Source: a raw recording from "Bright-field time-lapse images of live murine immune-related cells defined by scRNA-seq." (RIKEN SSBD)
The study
The depositors filmed single live mouse cells, then isolated them with an automated cell picker and profiled them by single-cell RNA sequencing, which gave each cell its type. One set covers three cell lines (T cell, leukemia, hematopoietic progenitor); the other covers primary blood CD4+ T, CD8+ T and B cells.

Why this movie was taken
It is one of many recordings in a collection pairing live-cell images with sequencing-defined type; it was not chosen for a particular event. It shows one cell assigned to the leukemia line, apparently imaged in a mixture of the three lines (inferred from the file name). Single-plane greyscale bright field, Nikon Ti2-E, 20x objective; there is no fluorescent marker, and brightness is optical contrast that depends on focus. 30 frames, 1 min apart, 0 to 29 min. The field is 32 x 32 µm, enlarged from 100 to 400 px (0.08 µm per pixel as shown), which adds no detail; contrast is fixed. The crop appears to be re-centred on the cell in each frame (inferred), so travel across the dish cannot be read, and other objects may shift because the crop moves. No treatment or control is recorded; medium, temperature and substrate are unknown.

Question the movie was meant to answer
No specific question is recorded for this movie. What can be asked is: do the cell's outline, shape, orientation and internal contrast change over 29 min, and if so how and when?

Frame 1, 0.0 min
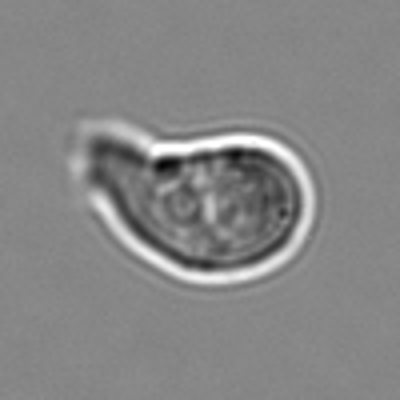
This is a single mouse leukemia-line cell, a blood-lineage cell that normally grows loosely attached or in suspension. In such cells, a thin actin cortex under the membrane, tensed by myosin II, resists internal pressure and favours a sphere. Local actin polymerization or a weak spot in the cortex lets the surface push out, and contraction at the other end can squeeze cytoplasm forward or pull in a tail. The nucleus usually fills much of the cell, so it limits how far the body can deform. The recording can show whether this balance shifts over half an hour, though not travel across the dish, because the crop probably follows the cell.

The cell begins already polarized. A rounded body about 12 µm across tapers into a blunt extension, giving a total length near 19 µm, and the surface is slightly concave where the two meet. The continuous refractile edge and structured interior suggest an intact cell. The granular, rounded contents of the body probably include the nucleus, but without a label I cannot assign its boundary or nucleoli. The extension is smoother and its tip blurred, so it probably lies above or below the focal plane. One frame cannot tell a leading protrusion from a trailing uropod.

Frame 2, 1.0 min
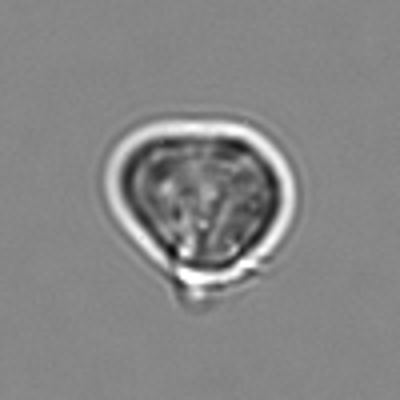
The cell has given up its elongated form within a minute and drawn into a compact, rounded-triangular body. Its longest dimension falls from about 19 to 15 µm, and the broad extension and the concave neck are gone from view. Probably myosin II contracted the cortex and pushed the extension's cytoplasm back into the body, while any actin polymerization holding it out stopped. Retraction this fast is plausible for a weakly attached blood cell.

The cell is still not symmetrical. It narrows to a flattened, uneven edge, where a faint nub about 2 to 3 µm across and a second, finer projection stand several micrometres apart. This edge lies between a quarter and a third of a turn round from where the extension was, and the old site is now smooth. Retraction in place is therefore not enough. Either the cell rolled or turned, carrying the pole with it and perhaps tipping it along the optical axis, or it withdrew one extension and made small protrusions elsewhere. Streaks converge on the uneven edge, so the contents have shifted or turned too. The largely continuous outline argues against lysis.

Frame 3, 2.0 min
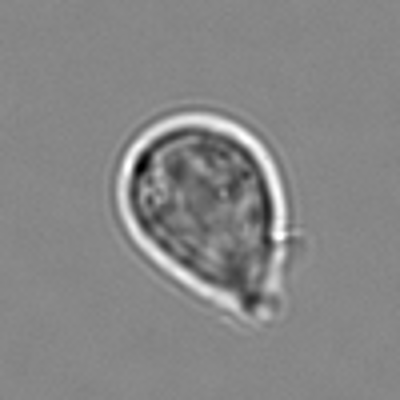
The cell is elongating again, now as a teardrop. It stretches from about 15 to 18 µm while its body narrows to about 12 to 13 µm, so its contents are probably being redistributed rather than added to. The taper ends in a knob about 2 µm across, and a fine projection stands beside it. Both resemble the pair on the uneven edge a minute ago, carried round together by roughly an eighth of a turn, so the cell probably kept that pole and swung its axis round instead of building a new one.

The two ends are now clearly different, one smooth and rounded, the other narrow and knobbed. The knobbed tip could be a contractile, uropod-like rear, where myosin II squeezes the cortex, or the beginning of small actin-driven protrusions at a front. A tip tethered to the dish would look similar, and without visible travel I cannot choose between them. The rapid return of length weakens the case for full retraction at 1 min, because a tilted cell settling flat would also restore it. Streaks in the contents now run along the taper, consistent with cytoplasm being drawn into it.

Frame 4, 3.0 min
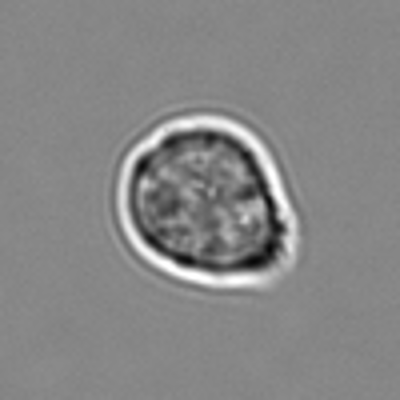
The cell has shortened again, this time pulling in its tapered pole. Its long axis drops from about 18 to 16 µm, the body broadens slightly, and the knob and fine projection are no longer distinct. The same pole, turned a little further in the same sense, keeps a blunt corner with a ragged, finely serrated edge. Cytoplasm was probably pushed from the taper back into the body by myosin II contraction. The serration could be surplus membrane left as small folds or short retraction fibres, or a row of small actin ruffles. Tilting could also shorten the profile, but would not by itself readily explain the crumpled edge, so active reshaping of the pole gains some support. If the tip was tethered, the hold was weak or has been released.

On the opposite, previously smooth side, a shallow notch now separates two low bulges. This may be a local cortical contraction or the margin of a new protrusion. The streaks along the taper have given way to a mottled interior, as expected if the contents were redistributed or turned.

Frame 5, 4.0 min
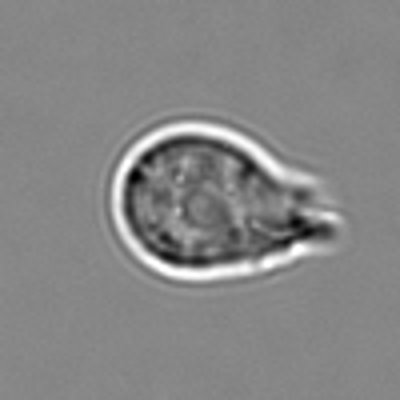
The cell has lengthened again from the pole it pulled in a minute ago, returning to a teardrop nearly 19 µm long with a body near 12 to 13 µm wide. The ragged corner has become a taper ending in a fork: a dense prong and a fainter, blurred one beside it. This recalls the knob and fine projection at 2 min, so the pole probably persists through each shortening. Streaks again run along the taper into the denser prong, as if cytoplasm or cytoskeleton were drawn into it.

The narrow pole has also been carried round in one sense at every step, and now points about half a turn from where the extension lay at 0 min. Steady rotation of a cell that keeps its polarity explains this more simply than a fresh pole each minute, although the first step, when the pole also changed form, is less certain.

Long and short forms have now alternated in every frame. Repeated extension and myosin-driven retraction could do this, but so could a tailed cell rocking in and out of the focal plane; one-minute sampling cannot give the true rhythm.

The opposite side is smooth again, so its notch was transient rather than the start of a lasting protrusion. A rounded feature about 3 to 4 µm across now shows mid-body, possibly a nucleolus or vacuole.

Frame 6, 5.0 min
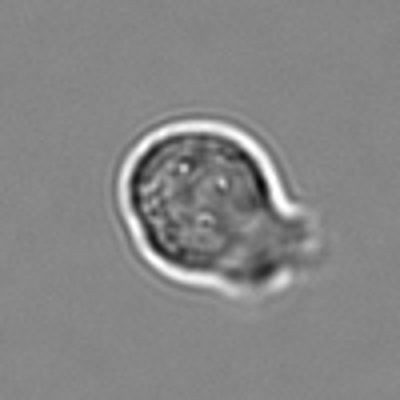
The cell is gathering its forked taper into a broad, blunt lobe while the main body rounds up. Total length falls modestly, from about 19 to 17 µm, and the body is now nearly circular, about 12 to 13 µm across. A clear concave neck divides it from a lobe some 6 to 7 µm wide, much like the form at 0 min. Myosin II tension probably rounded the body and pushed cytoplasm into a softer, less constrained pole; a contracting uropod that bunched its membrane could look similar.

The lobe is strongly blurred while the body edge stays crisp, so the pole now probably lies above or below the focal plane. This strengthens tilting as part of the repeated length changes, and the pole has also swung to one side.

The rounded mid-body feature has given way to small bright spots, possibly vesicles or nucleoli, with fine granules gathered opposite the lobe. The contents have therefore shifted or turned with the body, and their identities remain open.

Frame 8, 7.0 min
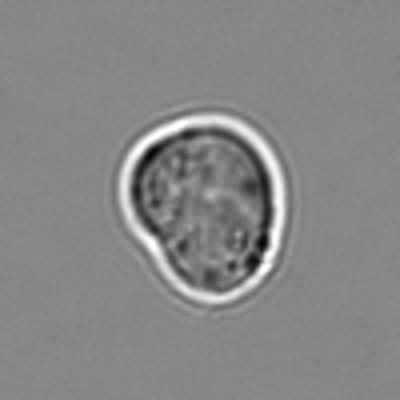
The cell first sharpens its old pole, then takes it back into a compact, smooth-edged body. At 6 min it is a teardrop still about 17 µm long, and a short, frilled tip 4 to 5 µm across is nearly in focus. By 7 min the frill is gone, the length is about 15 µm, and a broad, rounded lobe points about a quarter turn away, with one shallow flank notch. Myosin II contraction probably drew in the tip, whose surplus membrane may survive as the dark spots clustered along the lobe's edge near the old pole. Tipping the frill out of view remains possible, but the crisp, closed outline favours at least partial retraction.

The 5 min lobe was therefore probably this frilled pole out of focus, rather than cytoplasm swelling into a soft region. At 6 min the fine granules gather opposite the frill, as they did at 5 min. At 7 min some remain on that side of the body while others lie in the new lobe, so they no longer mark one end. The notch could be a local contraction or the neck of a new bulge.

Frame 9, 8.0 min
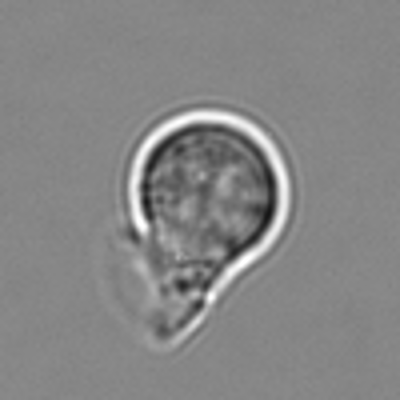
The cell has extended again from the side where its broad lobe sat a minute ago, growing from about 15 to 19 µm while its body rounds to about 13 µm across. The lobe probably held the pole's cytoplasm in gathered form, released here as cortical contraction eased or pushed outward as the body tightened. Tilting could still contribute.

A faint sheet about 3 to 4 µm wide now flanks the taper, where the refractile edge breaks off. It is probably a thin lamella or membrane veil, although an out-of-focus bleb could look similar. The taper's opposite edge stays sharp, so the two flanks differ in thickness or height.

The cues to front and rear conflict. Thin veils carried on fine spikes are typical of actin-driven ruffles at a leading edge [PMC11507850], which would make this pole a front. Yet dark granules pack the taper's base beyond a curved line that may be the nuclear margin, and in migrating leukocytes organelles such as the microtubule-organizing centre often lie behind the nucleus toward the uropod [PMC2808253]. I cannot assign this pole as front or rear from its form alone.

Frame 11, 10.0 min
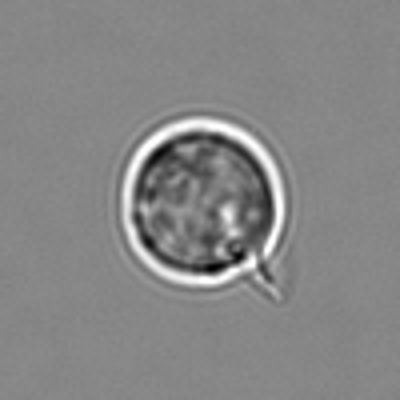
The cell has drawn its broad taper into the body and rounded up almost completely, keeping only thin surface projections. By 9 min the flanking veil has gone from the taper's side and the body is nearly round, about 13 to 14 µm across, with a spike about 2 µm long. A very faint sheet now hugs the body just outside the rim, running from the spike round roughly a quarter of the circumference. The body stays round at 10 min, when the sheet is no longer distinct and a straight tail about 4 µm long stands near where its middle was. Myosin II tension in the cortex probably returned the taper's cytoplasm to the body, leaving thin membrane outside it.

Between the two frames the tail's position shifts by about a quarter turn, but the whole cell need not have swivelled. A thin sheet looks faint when seen face-on and becomes a sharp line when it stands edge-on, so the 10 min tail may be the 9 min veil folded up or turned. A retraction fibre, or a swivelled persistent stalk, would also fit. Two successive round frames also break the earlier alternation between long and short. The largely continuous outline gives no sign of lysis.

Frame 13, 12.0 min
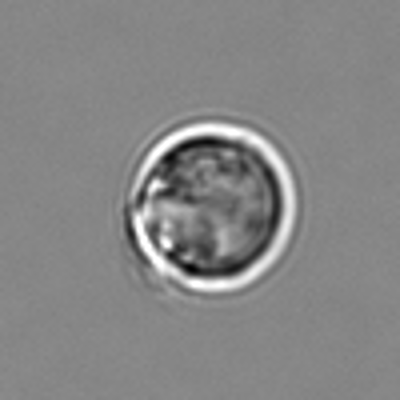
The cell briefly pushes its contents back toward the tail-bearing pole, then rounds up again. At 11 min the stalk is gone and the body is an oval about 14 by 12 µm. A broad lobe fills the tail side, marked off by a notch in one flank and a strong transverse band that is probably a fold in the surface or the margin of the nucleus. Dark granules pack the lobe, and its edge breaks off near the former tail base, so this is probably the same pole, its stalk drawn in or tipped out of view. Cytoplasm may have re-entered it as cortical tension eased.

By 12 min the body is nearly circular, 13 to 14 µm across. A thin, faint crescent hugs its edge about a quarter turn from the old tail, with bright spots just inside. It may be a thin sheet lying against the body, or the pole's surplus membrane folded there. The contents look different in each of these frames, and the strong band does not survive into the second, so the cell may have rolled, placing the lobe above or below the body, as well as contracted.

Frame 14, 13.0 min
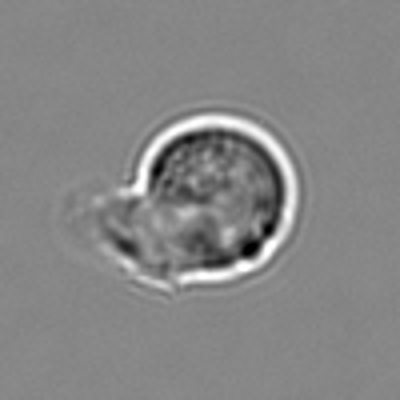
The cell has put its broad pole out again, from the same side where the faint crescent and bright spots lay a minute ago. The lobe is about 8 µm wide at its base, and its blurred tip brings total length back to roughly 17 to 19 µm. The body's refractile rim does not cross the lobe's base, so cytoplasm is probably continuous between them. Cortical tension there may have eased while myosin II kept the rest of the body round, or actin polymerization may have pushed the pole out.

The interior of the body keeps much the same pattern, turned by only about 15 degrees, while the lobe appears. Wholesale rolling would have brought different contents into focus, so here the pole itself probably unfolded or protruded from a nearly stationary body. The lobe's outer flank begins at a small step in the outline, close to where the crescent ended, so the crescent may have been the margin of a sheet lying against the body that has now opened outward. The uneven lobe with a faint, veil-like end looks more like a ruffling sheet than a simple rounded bleb, although its tip is out of focus.

Two dark patches now lie under a slightly flattened stretch of edge away from the lobe, perhaps local cortical folding or granules pressed there.

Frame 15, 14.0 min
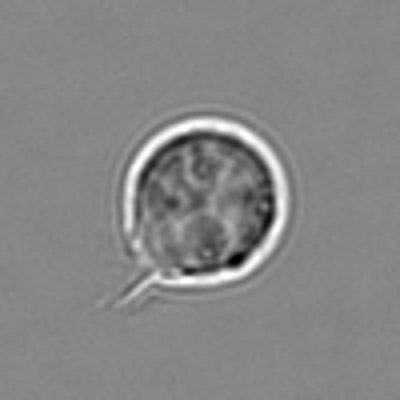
The cell has taken its broad lobe back into a nearly round body, 13 to 14 µm across, leaving a straight, thin tail about 4 to 5 µm long. The tail leaves from near the step where the lobe's outer flank began, and the refractile rim beside it stays weak over about 4 µm, roughly half the lobe's former base. This is therefore probably the same pole, its cytoplasm squeezed into the body by myosin II tension and its membrane gathered into a stalk or into a thin sheet now standing edge-on. The body need not visibly swell, because the lobe's volume is small.

The body itself has hardly moved. Its internal pattern is recognizably that of a minute ago, turned by only about 15 degrees, and the dark patch and flattened edge stay close to where they were. The lobe's collapse is thus better explained by reshaping of the pole than by the whole cell tipping. A slight change of focus or of contents remains likely: the fine granules have given way to pale bands and a smooth, rounded feature about 3 to 4 µm across, perhaps a nuclear lobe or vacuole. The tailed sphere resembles that at 10 min, so a tailed round form recurs.

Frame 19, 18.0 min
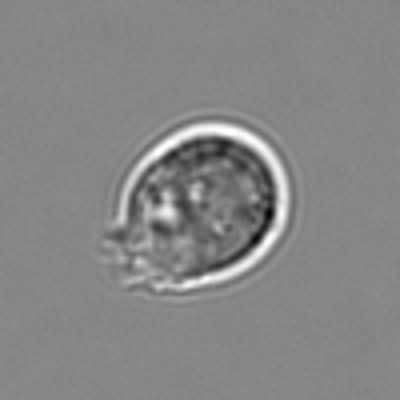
The cell has kept its specialized pole while nearly closing, then reopening, the join between it and the body. At 15 min the body, its interior pattern still close to that of a minute before, tapers into a frill of fine projections. By 16 min the body is round, about 13 µm across, and its refractile rim almost crosses the frill's base between two bright spots. At 17 min only a bright nick about 2 µm wide remains. Myosin II tension probably gathered cytoplasm into the body and bunched membrane at the pole, although tipping could hide part of it.

By 18 min the cell is egg-shaped, roughly 16 by 12 µm, and the rim opens over 5 to 6 µm into a ragged, multi-pronged edge. Cytoplasm has probably re-entered the pole as local tension eased. Bright spots deep to it may be vesicles or vacuoles, newly in focus or drawn in.

From 15 to 18 min the pole swings but stays on one side. Its frill appeared while the body barely turned, so the thin tail of 14 min was probably the same membrane in another form. Short, uneven spikes that rearrange every minute fit a ruffling edge, because spike-and-veil ruffles in other cells form within a minute and keep turning over [PMC11507850]. Passive folds or retraction fibres remain possible; a smooth bleb does not fit.

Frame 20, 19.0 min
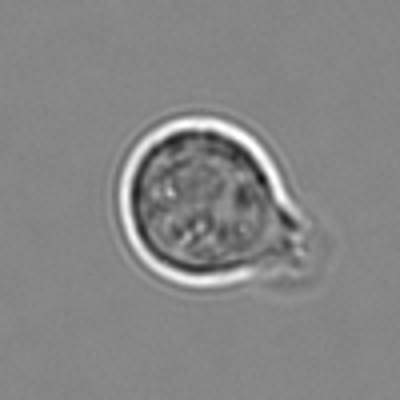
The cell now carries its frilled pole a little over a quarter of a turn from where it was a minute ago, while the old site has closed into a smooth, continuous rim. The cell may have swivelled or tumbled as a whole, because the new tip has the same dark base and short prongs. But ruffles in other cells can form within a minute [PMC11507850], so the cell could also have smoothed one edge and raised another. The internal pattern cannot be matched to the previous one by any simple in-plane turn, and the bright spots once just inside the pole do not clearly keep their place beside it. Rolling out of the plane, or mixing of the contents, probably contributed; repolarization stays open.

The main body has become rounder, about 13 µm across, and narrows into the tip, consistent with cortical tension gathering cytoplasm. A faint sheet reaches 2 to 3 µm past the prongs, recalling the veil at 8 min; it is probably a thin lamella, or an out-of-focus part of the pole. A faint arc facing the taper may be the nuclear margin.

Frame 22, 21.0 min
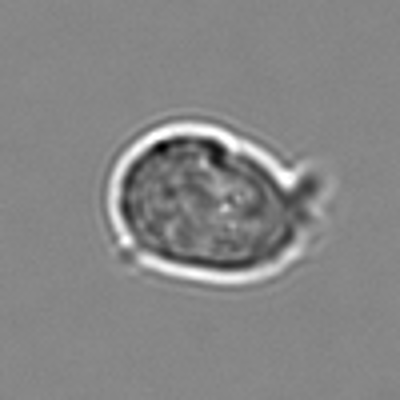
The cell first gathers its contents into the body, then elongates and becomes irregular at several places on its surface. By 20 min the body is nearly round, about 13 to 14 µm across, and the frilled pole has narrowed to a few parallel prongs about 4 µm long. Myosin II tension probably squeezed cytoplasm from the taper, leaving folds or retraction fibres, and their sharpness argues against tipping alone.

By 21 min the body is an oval about 15 to 16 µm long. The pole, now a blurred, forked tuft, sits roughly an eighth of a turn away, so it has swung again and partly left focus. Dark patches under one flank at 20 min are followed by a sharp inward notch and a step in the rim there, perhaps a local cortical fold or contraction furrow. A small nub also interrupts the edge nearly opposite the tuft; it may be a second membrane fold, or something attached to the surface. My single-pole account may therefore be too simple.

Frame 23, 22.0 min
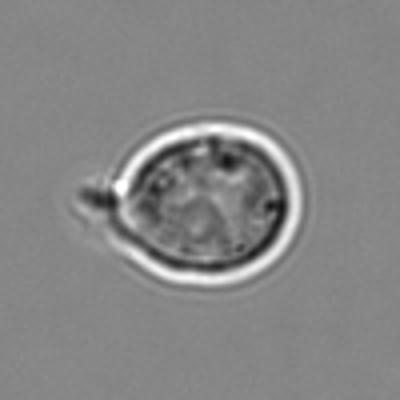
The cell now carries its specialized pole on nearly the opposite side, as a dense tail about 3 µm long with a faint veil alongside, while the old tuft site has closed into a smooth rim. The body has compacted to about 14 by 13 µm and the flank step has smoothed, consistent with a tensed cortex.

Two routes fit. The small nub seen a minute ago, about a tenth of a turn from the new tail, may have grown while the tuft was drawn in; a dark spot under the rim near the old site could be its folded membrane. Alternatively, the whole cell rolled over. A dark patch remains close to the former notch, which argues against a half-turn in the image plane, but the cell could have flipped about an axis through that flank. A ringed, bright-centred feature, possibly a vesicle, now lies near the new tail, much as bright spots lay toward the tuft, which modestly favours rolling. The nub has no clear counterpart, so whether it was a second pole stays unresolved.

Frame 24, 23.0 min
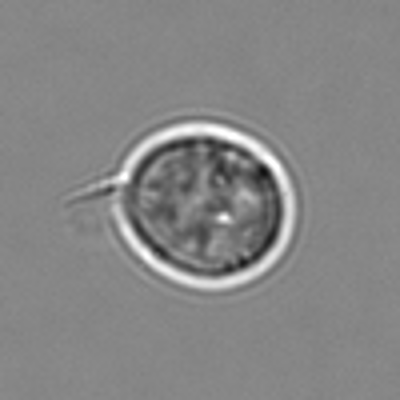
The cell keeps its pole on the same side this time, while the dense, stubby tail becomes a thin, straight one about 5 µm long, up from about 3 µm. The body rounds slightly to about 14 by 13 µm, and the shallow taper leading into the tail is smoothed away. Myosin II tension probably drew the remaining cytoplasm into the body and left a narrow membrane stalk, although a flat fold turned edge-on would also look longer and thinner. The tail shows as paired fine lines with a faint veil still beside it, which suits a fold or bundled retraction fibres.

The contents shifted more than the surface. The ringed feature now seems to lie deeper, several micrometres from the tail, and a dark patch has probably moved along the rim. If these are the same structures, the interior moved relative to a nearly fixed pole, so my use of the ringed feature as support for whole-cell rolling at 22 min is weakened. A new bright spot near mid-body may be a vesicle entering focus.

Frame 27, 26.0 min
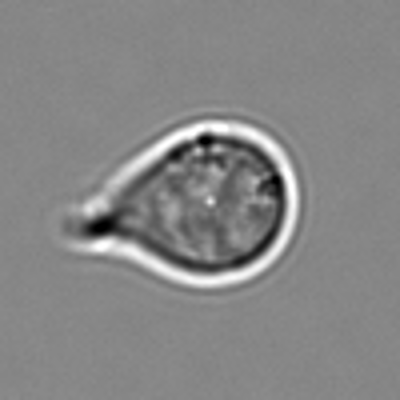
The cell rebuilds its thin tail into a broad taper over three minutes, turning from a tailed round form into a teardrop. At 24 min the body is still round, about 13 µm across, but the fine tail has become a dark, blurred tuft 2 to 3 µm wide. By 25 min the body bulges toward it, and by 26 min both flanks run straight into a dense, dark-cored tip. Total length is near 19 µm, little more than at 23 min, so cytoplasm has probably filled mainly the tail's base. Cortical tension there probably eased while the rest of the body stayed tensed, although the broadening by 24 min also fits a flat fold turning face-on and leaving the focal plane.

The pole has stayed on one side since 22 min, so its form can change without whole-cell tumbling. The dense stem without a clear veil now looks more like a uropod than the spiky frill at 18 to 20 min did, though blur may hide thin membrane. A small nub breaks the rim about a third of a turn away at 25 min and is gone by 26 min. Such bumps can therefore vanish without becoming tails, which modestly weakens my 22 min idea that one grew into the present pole.

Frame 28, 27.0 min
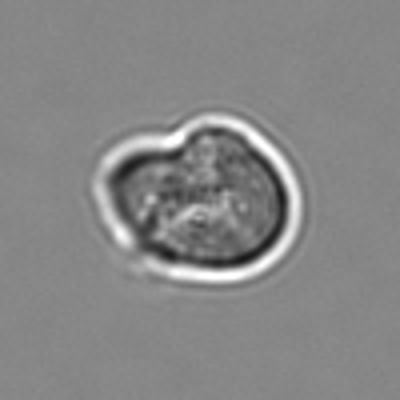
The cell has pulled in its tail and spread the pole's contents into a broad, blunt lobe, so total length falls from about 19 to 16-17 µm. The lobe is 8 to 10 µm across with a crisp rim. Cytoplasm has therefore probably filled and widened the pole, as myosin II drew in the tip and local cortical tension eased. Tilting alone fits poorly with this in-focus lobe, but could hide part of the tail. A rim gap about 2 µm wide, with a faint veil outside, lies less than a tenth of a turn from the old tail and is probably its remnant.

A notch separates lobe and body on one flank, close to the dark patch under the rim a minute ago. The same sequence occurred at 20 to 21 min, so such patches may mark cortex about to fold or contract. The indentation is one-sided, giving no sign of division. The bright spot and far-side patch are gone and a bright arc, possibly a nuclear margin, has appeared, so the contents shifted or turned too.

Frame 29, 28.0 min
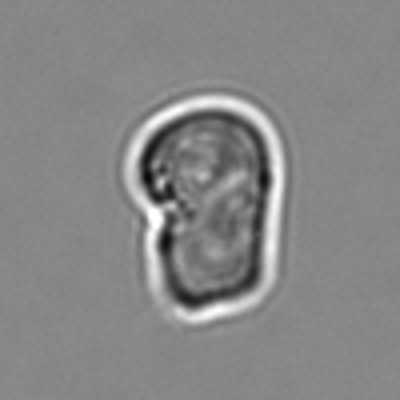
The cell has enlarged its blunt lobe into a second broad compartment and turned by about a quarter turn, stretching from about 16-17 to 18-19 µm long. The lobe is about 10 µm wide, against 12 to 13 µm for the body, and its closed, squared end shows no tail. Cytoplasm has probably moved into it as tension eased there, while myosin II held the rest in. The lobe is crisp, so tilting alone explains it poorly.

The outline is that of a minute ago carried round through about 90 degrees: body, lobe and sharp flank notch keep their order and spacing. The notch is therefore probably the 27 min one, deepened, and much of this step is rotation in the image plane. The interior has not been carried round so clearly. Dark granules and bright spots now cluster just inside the notch, much as they did near the old tail remnant, so contents or focal level changed as well, and an infolded pole at the notch is less likely but not excluded.

A dark spot marks only a slight bend on the opposite flank, so the narrowing remains one-sided and does not establish division. Dark patches may simply mark inward-curving edge, which weakens my idea that they predict folding. An oblique bright band inside could be a nuclear fold or margin.

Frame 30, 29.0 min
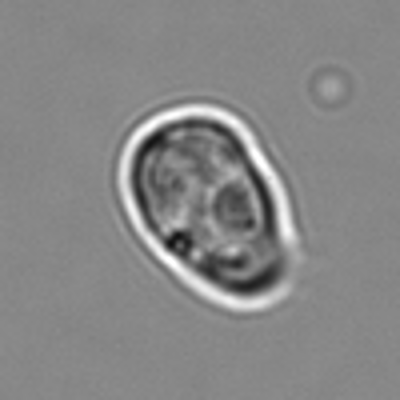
The cell has smoothed out its deep flank notch and merged lobe and body into one egg-shaped outline. It stays about 18 µm long and turns by roughly a tenth of a turn in the same sense as before. Cytoplasm probably evened out between the two compartments as the local fold relaxed and cortical tension became more uniform, although rolling could also hide the notch. Its disappearance with the cell still single argues against a division furrow.

Dark granules and bright spots still lie beneath that flank, carried round with the outline and now under an unbroken rim. They are therefore probably the same cluster, and they give no sign of an infolded pole reopening there. Instead, the rim fades over 2 to 3 µm on the far side of the narrower end, with a faint veil outside. This is probably the specialized pole back in view, which further weakens the idea that it was folded into the notch.

A rounded dark feature 3 to 4 µm across, possibly a nuclear lobe or vacuole, has appeared near the opposite flank. The cell therefore ends intact and still polarized. Its last two steps combine turning in the image plane with a real change of outline, while movement out of the plane cannot be excluded.

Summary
This leukemia-line cell stays intact and polarized for 29 min while repeatedly redistributing its contents between a rounded body, usually 12-14 µm across, and a changeable pole. Myosin II tension in the actin cortex probably rounds the body. Where that tension eases or actin pushes outward, cytoplasm can enter the pole; at other times only frills, veils or thin stalks remain outside a round body.

The cell begins elongated (about 19 µm), shortens by 1 min and alternates between long and short forms through 9 min, most weakly at 5-6 min. Over the first 4 min its narrow pole is carried round by about half a turn in one sense. The cell is nearly round with a thin tail at 10 and 14 min, and puts out a broad lobe at 13 min. The pole changes position sharply again at 18-19 and 21-22 min. From 22 to 26 min it stays on one side, lengthening as a thin tail and then broadening into a teardrop. A broad lobe and flank notch form at 27 min, turn by about a quarter turn by 28 min, and smooth into an egg shape by 29 min. Tilting or rolling probably contributes at several other steps.

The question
The movie answers this partly. Outline and shape clearly change, often within a minute: compare the lobed cell at 0 min, round body with blurred lobe at 5 min, broad lobe at 13 min, tailed oval at 22 min and egg at 29 min. Apparent orientation changes too, steadily over 0-4 min and abruptly at 6-7, 18-19, 21-22 and 27-28 min. Internal contrast shifts between streaks, granules, bright spots and rounded features, and between most frames I cannot follow these as the same structures.

How the changes arise is resolved for only a few steps. From 12 to 14 min the body's internal pattern persists, turning by only about 15 degrees per minute, while a lobe appears and becomes a thin tail; a frill follows at 15 min with the pattern still recognizable. Here the pole itself was reshaped and whole-cell tumbling is unlikely. From 27 to 29 min the outline turns in the image plane. Elsewhere a single focal plane and one-minute sampling cannot separate contraction and protrusion from rolling, and re-centring hides any migration.

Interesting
1. The pole takes several forms: spiky frill or faint veil (8, 15, 18-20 min), thin straight tail (10, 14, 23 min) and dense dark stem (22, 24-26 min). The frill and veil could be a ruffling, actin-driven front. Spike-and-veil ruffles form within a minute in other cells [PMC11507850], other leukemia-line cells in this collection carry such veils opposite a smooth, granule-rich end, and a thin sheet seen edge-on would look like a straight tail. The dense stem could instead be a uropod, so there may be two kinds of pole. Confidence is moderate for ruffling and low for the uropod. Label F-actin, Arp2/3, ezrin or CD44 and membrane, film in 3D and track migration.

2. The pole appears at new sites at 18-19 and 21-22 min as the old site becomes smooth. The cell may have rolled or repolarized; the interior matches no simple in-plane turn at either step, so both remain open. Test with nuclear and membrane markers, volumes every few seconds, and gentle tethering to block rolling.

3. One-sided notches appear at 21 and 27-28 min without division. They could be local cortical contractions. Confidence is low, because folds or viewing angle could also produce them. Image actin and myosin II reporters together, then ask whether para-nitroblebbistatin abolishes the notches.

